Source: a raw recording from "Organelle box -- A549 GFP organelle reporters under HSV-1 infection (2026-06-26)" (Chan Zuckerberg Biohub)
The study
Live A549 human lung adenocarcinoma cells, each well carrying one GFP-tagged organelle marker, are left uninfected or infected with mCherry-tagged herpes simplex virus 1 (HSV-1) at MOI 3 and imaged on a spinning-disk confocal.

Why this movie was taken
It is one of 32 infected fields (wells B1, C1) filmed with this marker, alongside 9 uninfected fields (well A1), as part of a collection recording organelles during infection. It was not chosen for what it shows. Four panels of one field: top left, GFP-tagged NPM1 (nucleolus marker), maximum projection that may not span the full cell depth; top right, label-free phase, one plane; bottom left, the virus's mCherry, which fills infected cells, one plane; bottom right, Hoechst (DNA), one plane. Seven frames at 0, 3, 6, 9, 12, 15 and 18 h after virus was added; 0.352 µm per pixel. Cells can move, divide or detach unseen between frames. Fluorescence is shown with gamma 0.7 and fixed contrast, and the brightest parts can saturate. Bleaching, drift and focus are uncorrected. Fields of one well may overlap and are not independent replicates.

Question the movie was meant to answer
Do the NPM1 signal, the DNA stain, the viral mCherry signal and the cells' appearance change over 18 h after HSV-1 is added, and if so when and in which cells?

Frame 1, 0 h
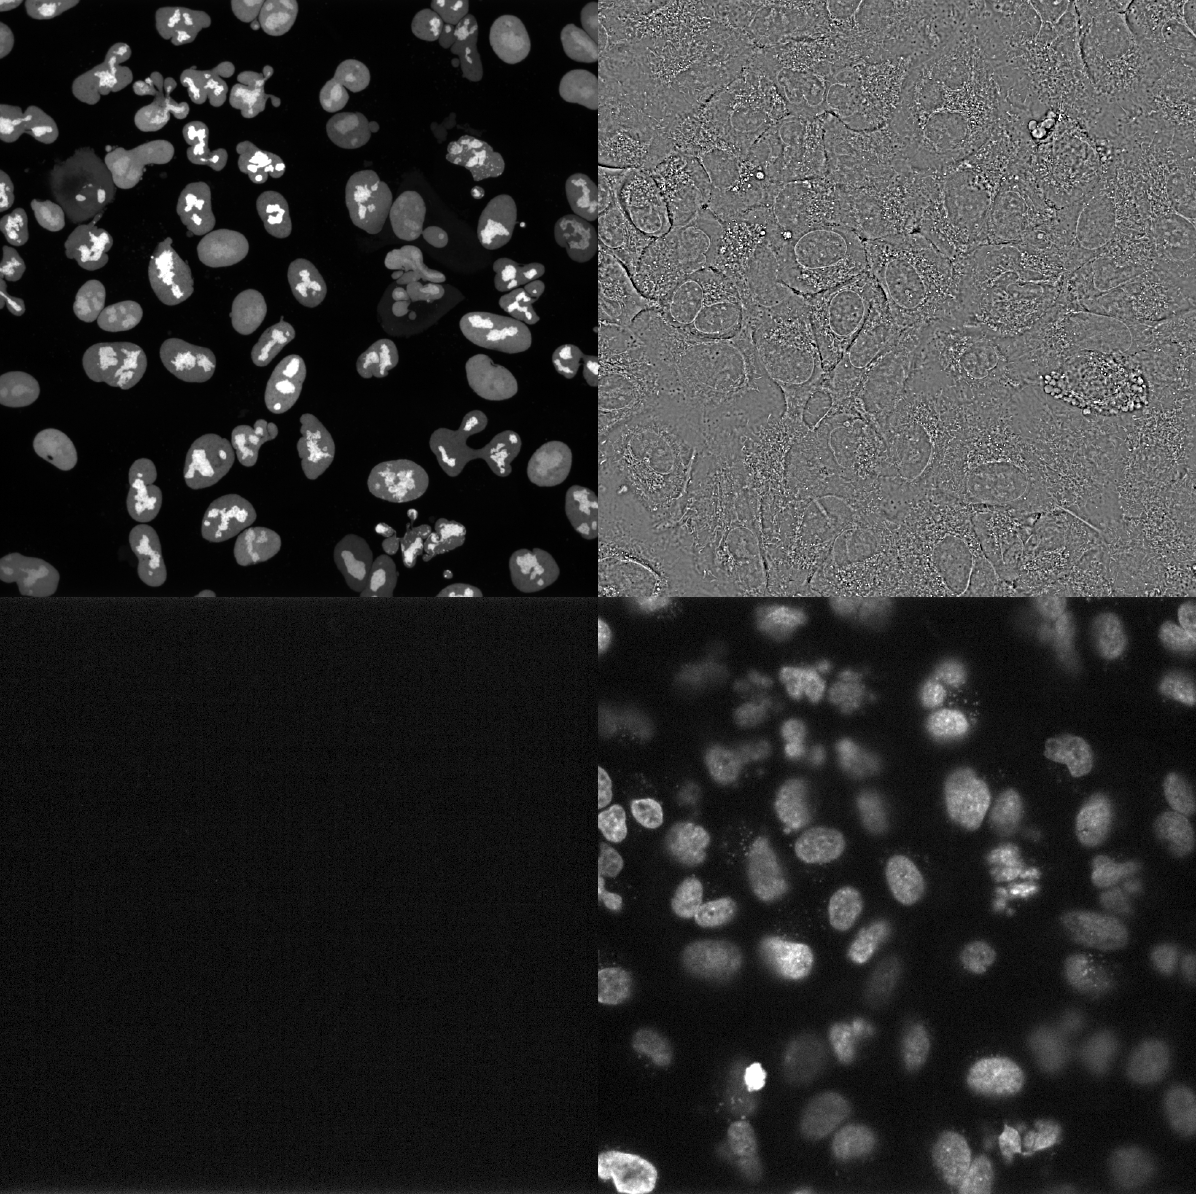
These A549 cells form a flat sheet, and in most of them the nucleolus is assembled. There NPM1 builds the outer granular component, binding ribosomal RNA and proteins while ribosome subunits mature. NPM1 also exchanges with the nucleoplasm, so its distribution reports nucleolar state. Here it fills bright, irregular, often branching nucleoli over a dimmer nucleoplasm.

The starting population is already mixed. In a sizeable minority of nuclei NPM1 is nearly even, with faint or no nucleoli, perhaps because rRNA synthesis is low or tagged protein exceeds its binding sites. A few cells also carry NPM1 in the cytoplasm. Several nuclei are lobed, bridged or broken into small bodies, suggesting earlier faulty divisions, and one compact, intensely Hoechst-stained body is probably a dying cell. Since virus has only just been added, none of this can readily be blamed on infection.

HSV-1 delivers its genome through nuclear pores, then transcribes and replicates it in the nucleus. In other studies it pushes host chromatin to the nuclear edge and disperses nucleolar proteins, NPM1 included, partly through viral UL24. No mCherry is detectable yet, as expected before viral gene expression; cells may already be taking up virus unseen.

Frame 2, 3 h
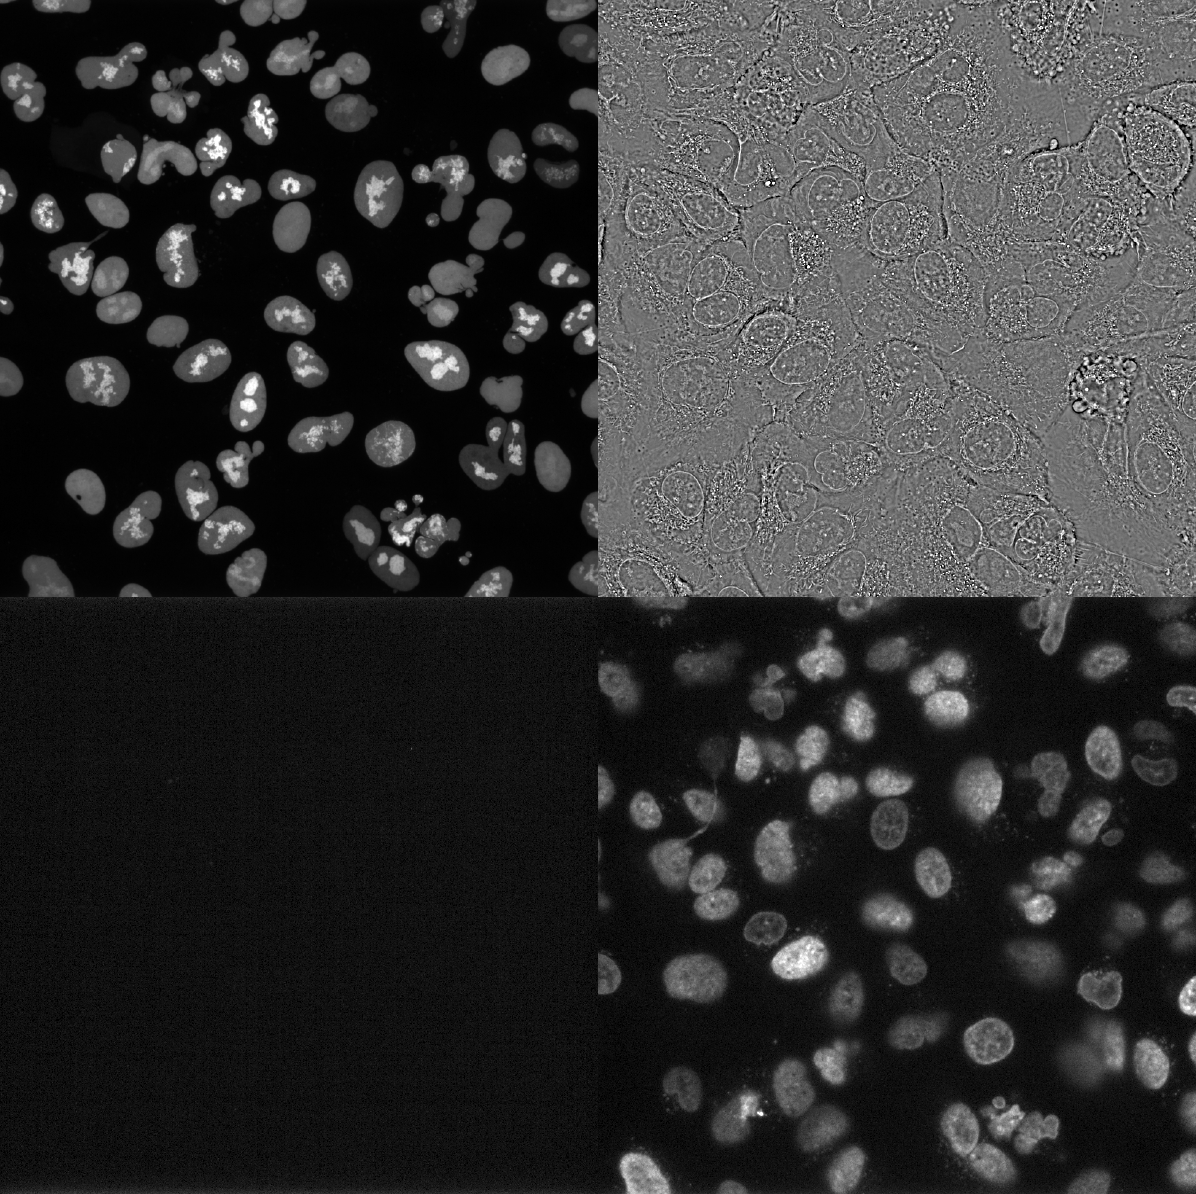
Nucleoli are loosening in many cells before any viral mCherry is detectable. NPM1 that filled fairly solid, branching masses at 0 h now often sits in finer, beaded or lacy clusters, brighter than the nucleoplasm by a smaller margin. The granular component is probably reorganizing, perhaps through altered rRNA synthesis or early viral activity, since HSV-1 can express its first genes before enough mCherry accumulates to see. Three uninfected fields lose some nucleolar contrast over the same 3 h but keep their nucleoli solid, so fading alone may be light or handling, whereas the fragmentation points to infection.

The response is uneven: one elongated nucleus keeps smooth, rounded nucleoli, and nuclei with nearly even NPM1 persist, as they existed before infection could act. Some nuclei now have a clearer Hoechst rim, but a focus change could produce this, so it is not yet evidence of chromatin pushed outward. The cells have shifted within a largely intact sheet. One nucleus trails a thin, Hoechst-positive thread toward a neighbour, probably a chromatin bridge from an earlier faulty division.

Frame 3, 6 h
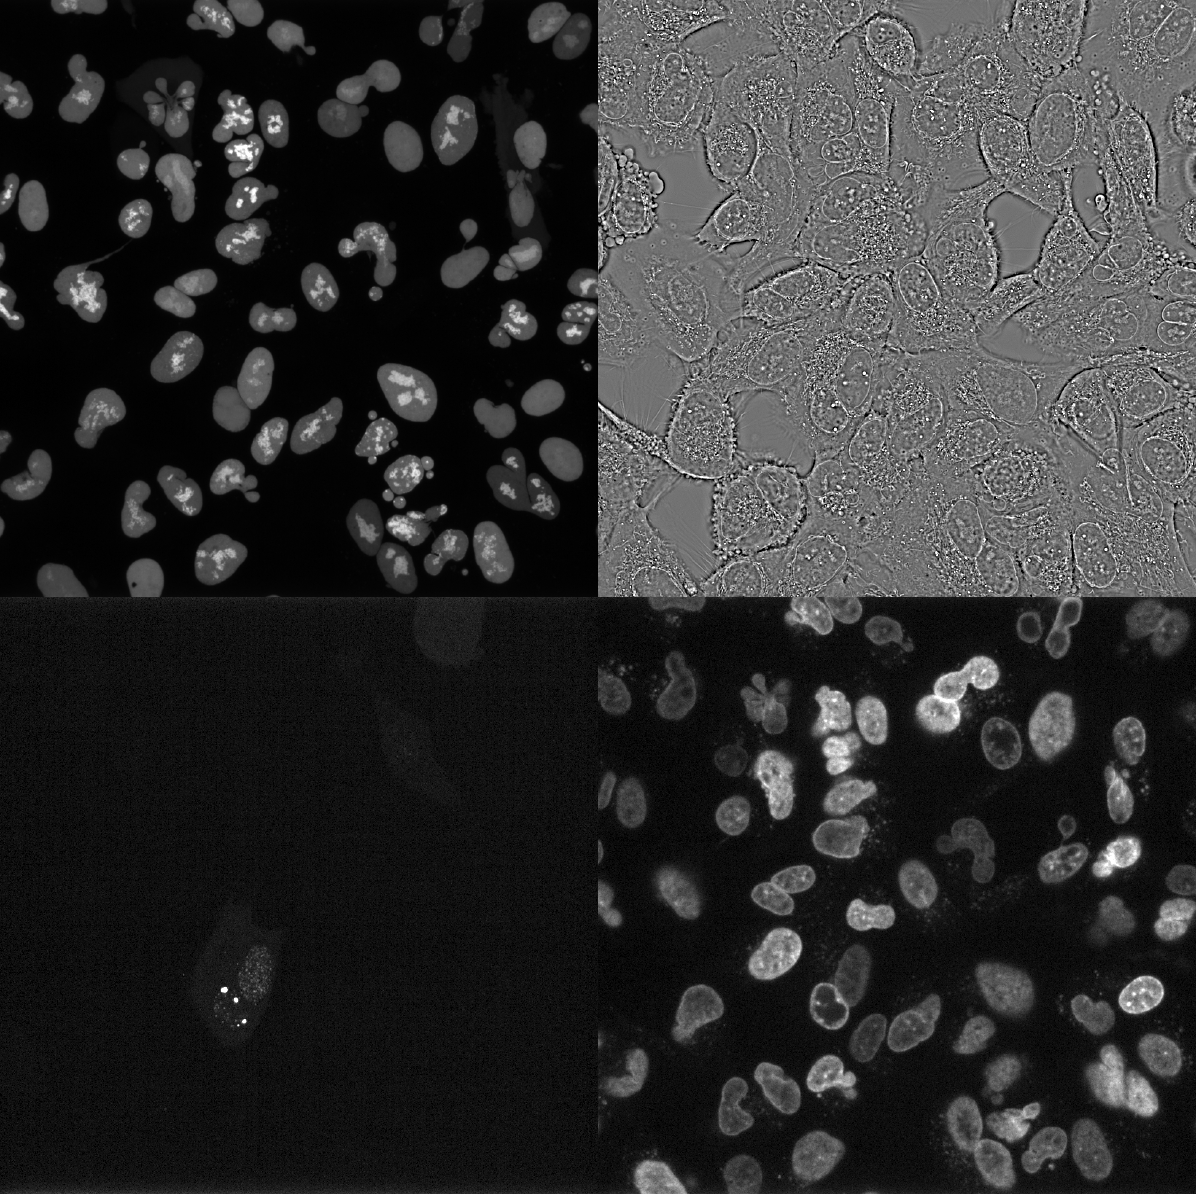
Viral gene expression is now detectable in a few cells, covering about 4% of the field. One cell, or a closely apposed pair, with two nuclei leads in the nucleus: one nucleus holds a few intense mCherry foci, the other fine speckles, over a faint cytoplasmic signal. The nucleus with intense foci has nearly even NPM1 and a Hoechst rim around a depleted interior, while its partner retains faint nucleoli. That pairing fits viral replication compartments displacing host chromatin while nucleolar NPM1 disperses. The foci suggest that some tagged viral product concentrates in the nucleus, but they cannot identify those compartments directly. A faintly positive elongated cell also combines even NPM1 with a Hoechst rim, making focus alone a less likely explanation for such rims. A third cell, at the field's edge, has a slightly stronger diffuse signal without foci. Even NPM1 predated infection in some cells, so causation remains uncertain.

Elsewhere, mCherry-negative cells often have dimmer, more fragmented nucleoli, continuing the earlier loosening. Gaps have opened between cells, probably through retraction or migration, and the long nuclear thread persists.

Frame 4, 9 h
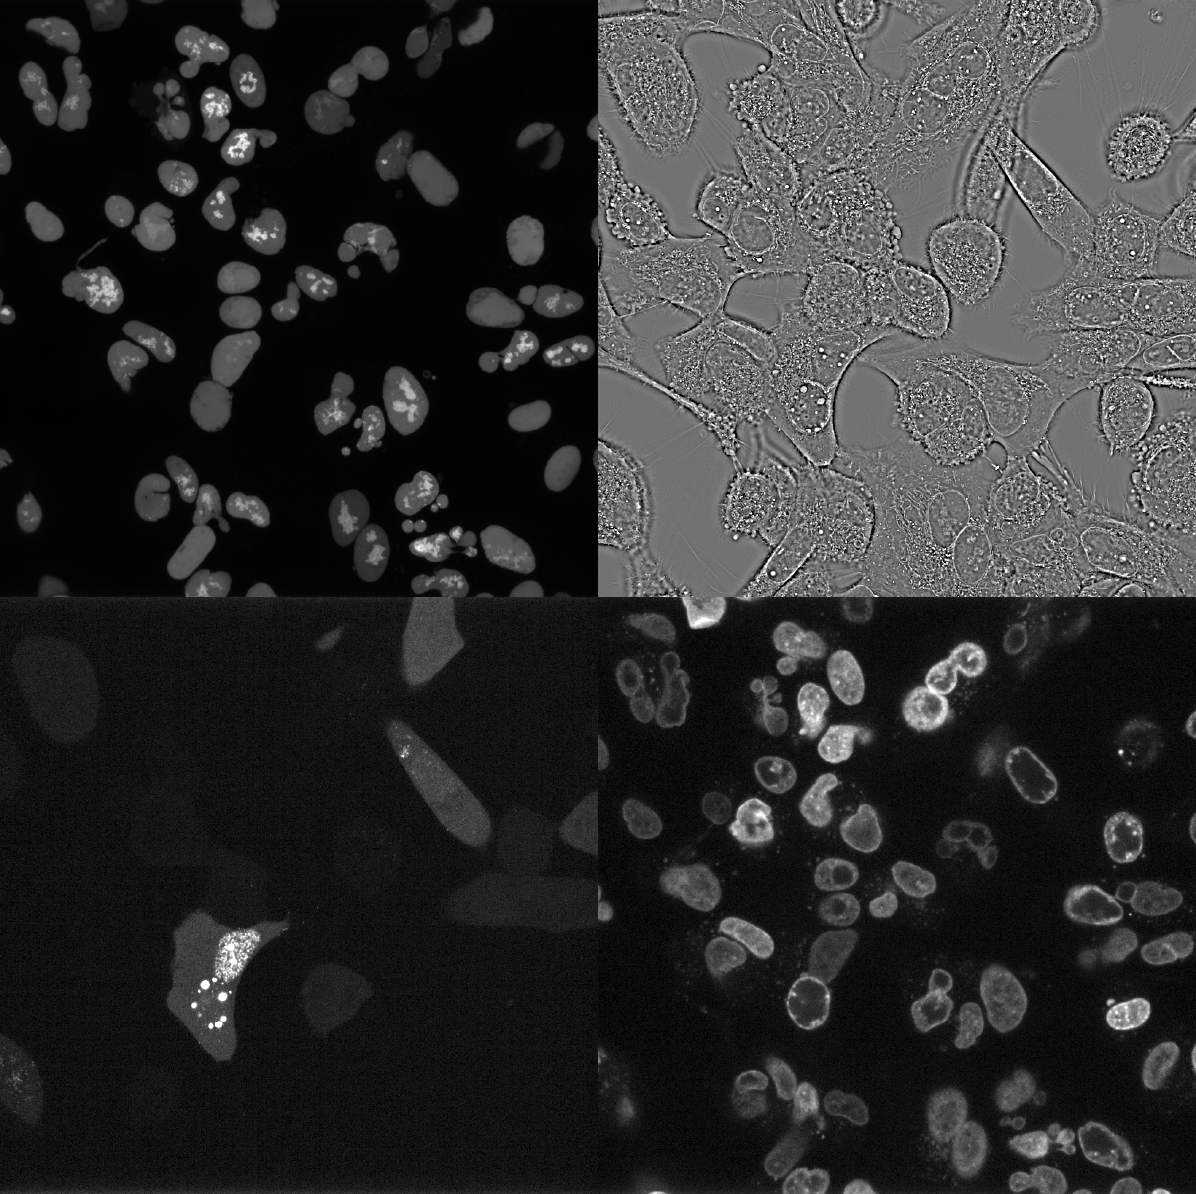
Viral gene expression is spreading through the sheet, now about 16% of the field, and host nuclei are being remodelled most where it is strong. In the leading cell, mCherry rises sharply and outlines one cytoplasm around both nuclei, favouring a single binucleate cell. The nucleus with large foci has swollen by about a quarter in projected area, its Hoechst reduced to a thin rim, as expected if replication compartments expand. Its densely speckled partner has now almost lost its faint nucleoli without obvious chromatin emptying, so the nuclei are progressing differently, perhaps because they received different numbers of viral genomes.

The elongated cell has brightened, with even NPM1 and a sharp Hoechst rim. Several newly, weakly positive cells show rims or peripheral chromatin clumps, yet some retain beaded nucleoli, so NPM1 dispersal does not strictly accompany detectable mCherry. Nor does chromatin wait for the reporter: one large oval nucleus without detectable mCherry already has a clumped Hoechst rim while its NPM1 is still beaded. Many negative cells keep distinct nucleoli.

Gaps have widened and several cells have rounded or narrowed, probably through weakened adhesion. Some rounded cells lack clear mCherry, so stress or undetected infection could contribute.

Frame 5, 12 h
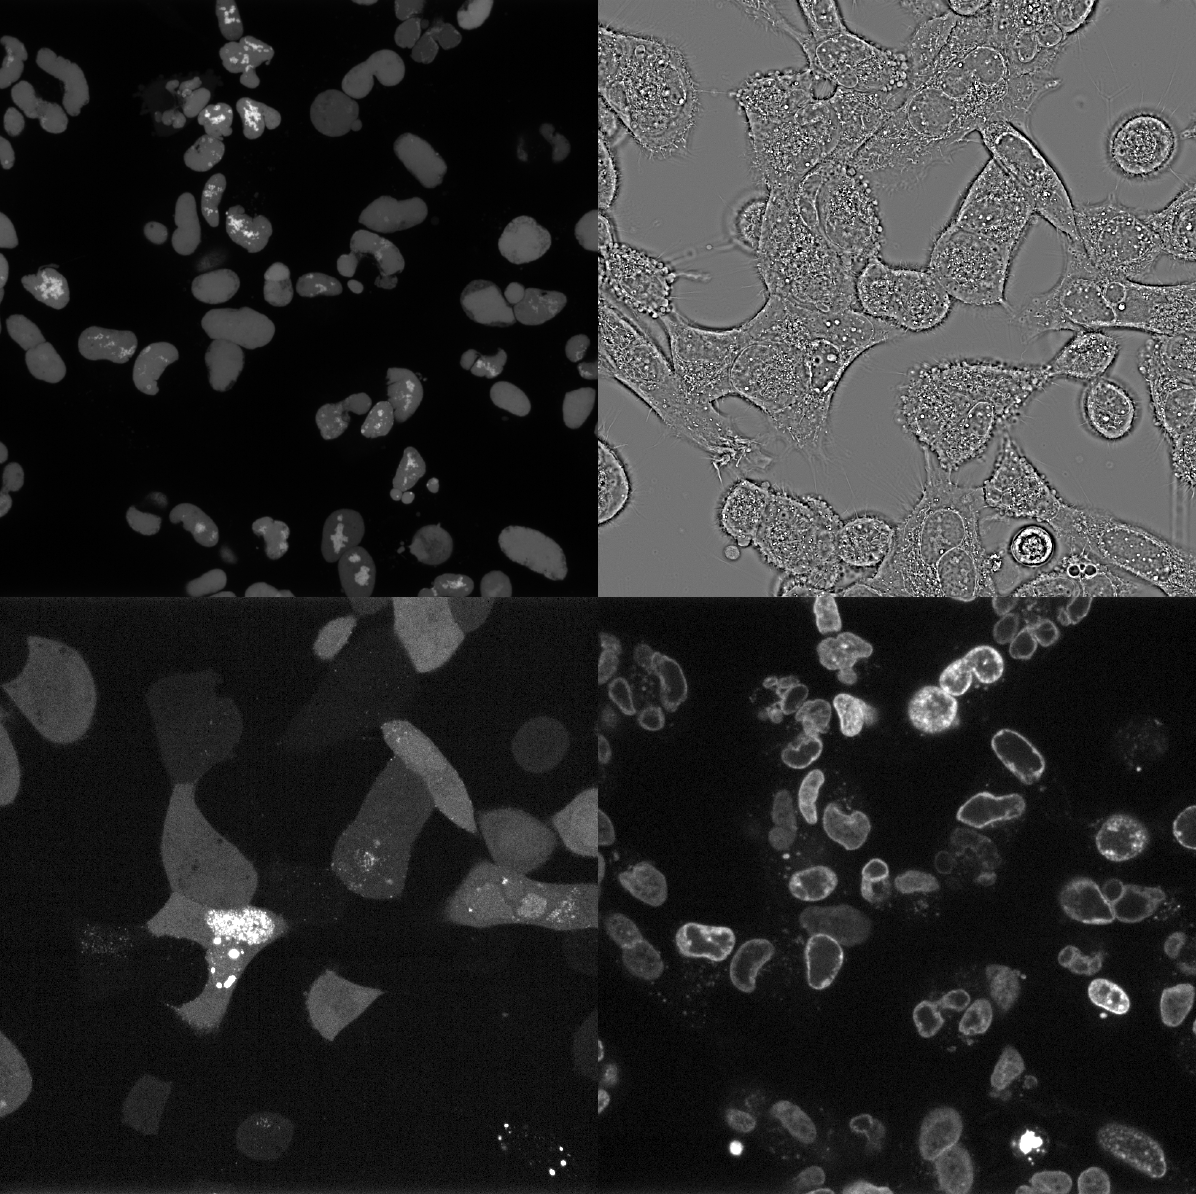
Viral gene expression has now moved from a few cells to many, doubling to about 31% of the field. Most positive cells fill diffusely with mCherry, brightening over 3 h, as expected if cells reached productive expression at staggered times. Foci in the leading cell's previously speckled nucleus have nearly merged, probably because tagged viral product keeps accumulating, although saturation blurs them.

One large oval nucleus gives the clearest sequence. At 9 h it had peripheral chromatin, beaded nucleoli and no detectable mCherry; now it contains mCherry foci and nearly even NPM1 with small gaps. Chromatin moved first, then reporter and nucleolar dispersal within one interval, and its Hoechst is now coarsely speckled. A second nucleus, with faint mCherry speckles, likewise has strongly peripheral chromatin while keeping beaded NPM1. Beside a rounded cell, an mCherry-negative pair keeps compact nucleoli and fairly even chromatin.

One cell that was rounded but mCherry-negative at 9 h is now weakly positive, so undetected infection probably preceded detection there. That other rounded cell, whose nucleus was fragmented, has condensed its DNA without clear mCherry; it is probably dying, perhaps after a failed mitosis, of uncertain cause.

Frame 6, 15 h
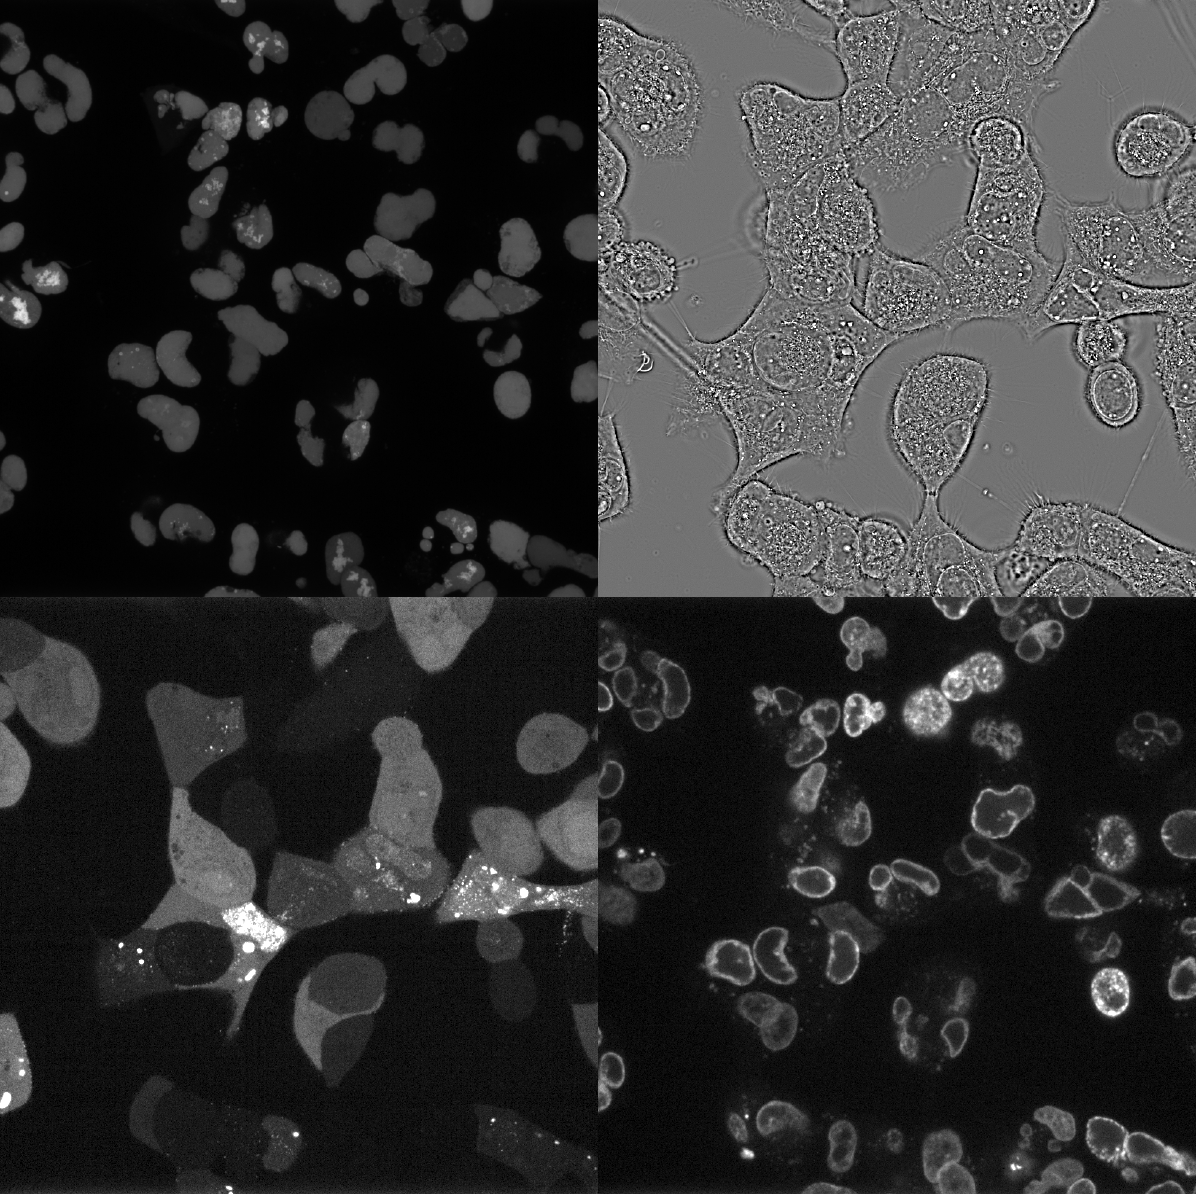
Viral gene expression continues to recruit cells and intensify, now over about 44% of the field, while nucleolar NPM1 is lost in more nuclei. The nucleus that kept beaded NPM1 despite strongly peripheral chromatin has now become nearly even, as its faint mCherry speckles give way to fewer, brighter foci. There, chromatin remodelling preceded most nucleolar dispersal. Another pair, beside the leading binucleate cell, shows the opposite combination: NPM1 is nearly even, with only faint nucleolar traces, while Hoechst is still fairly even and mCherry undetectable. The pair seen earlier with compact nucleoli keeps them. A C-shaped nucleus with a sharp rim lies in a dim outline enclosed by brighter cells; faint, speckled mCherry fills it, so this cell too is probably infected.

In a multinucleate cell with a long cytoplasmic arm, puncta have brightened sharply and extend beyond the nuclei into that arm, perhaps as viral assemblies or vesicles accumulate; the marker cannot distinguish these.

Cells that were broadly spread are now smoother and more contracted, with one cluster tethered by a thin neck, consistent with weakening adhesion. Two weakly positive cells flank its brighter member; delayed primary infection or cell-to-cell spread could explain them. The condensed, probably dying cell is reduced to fragments.

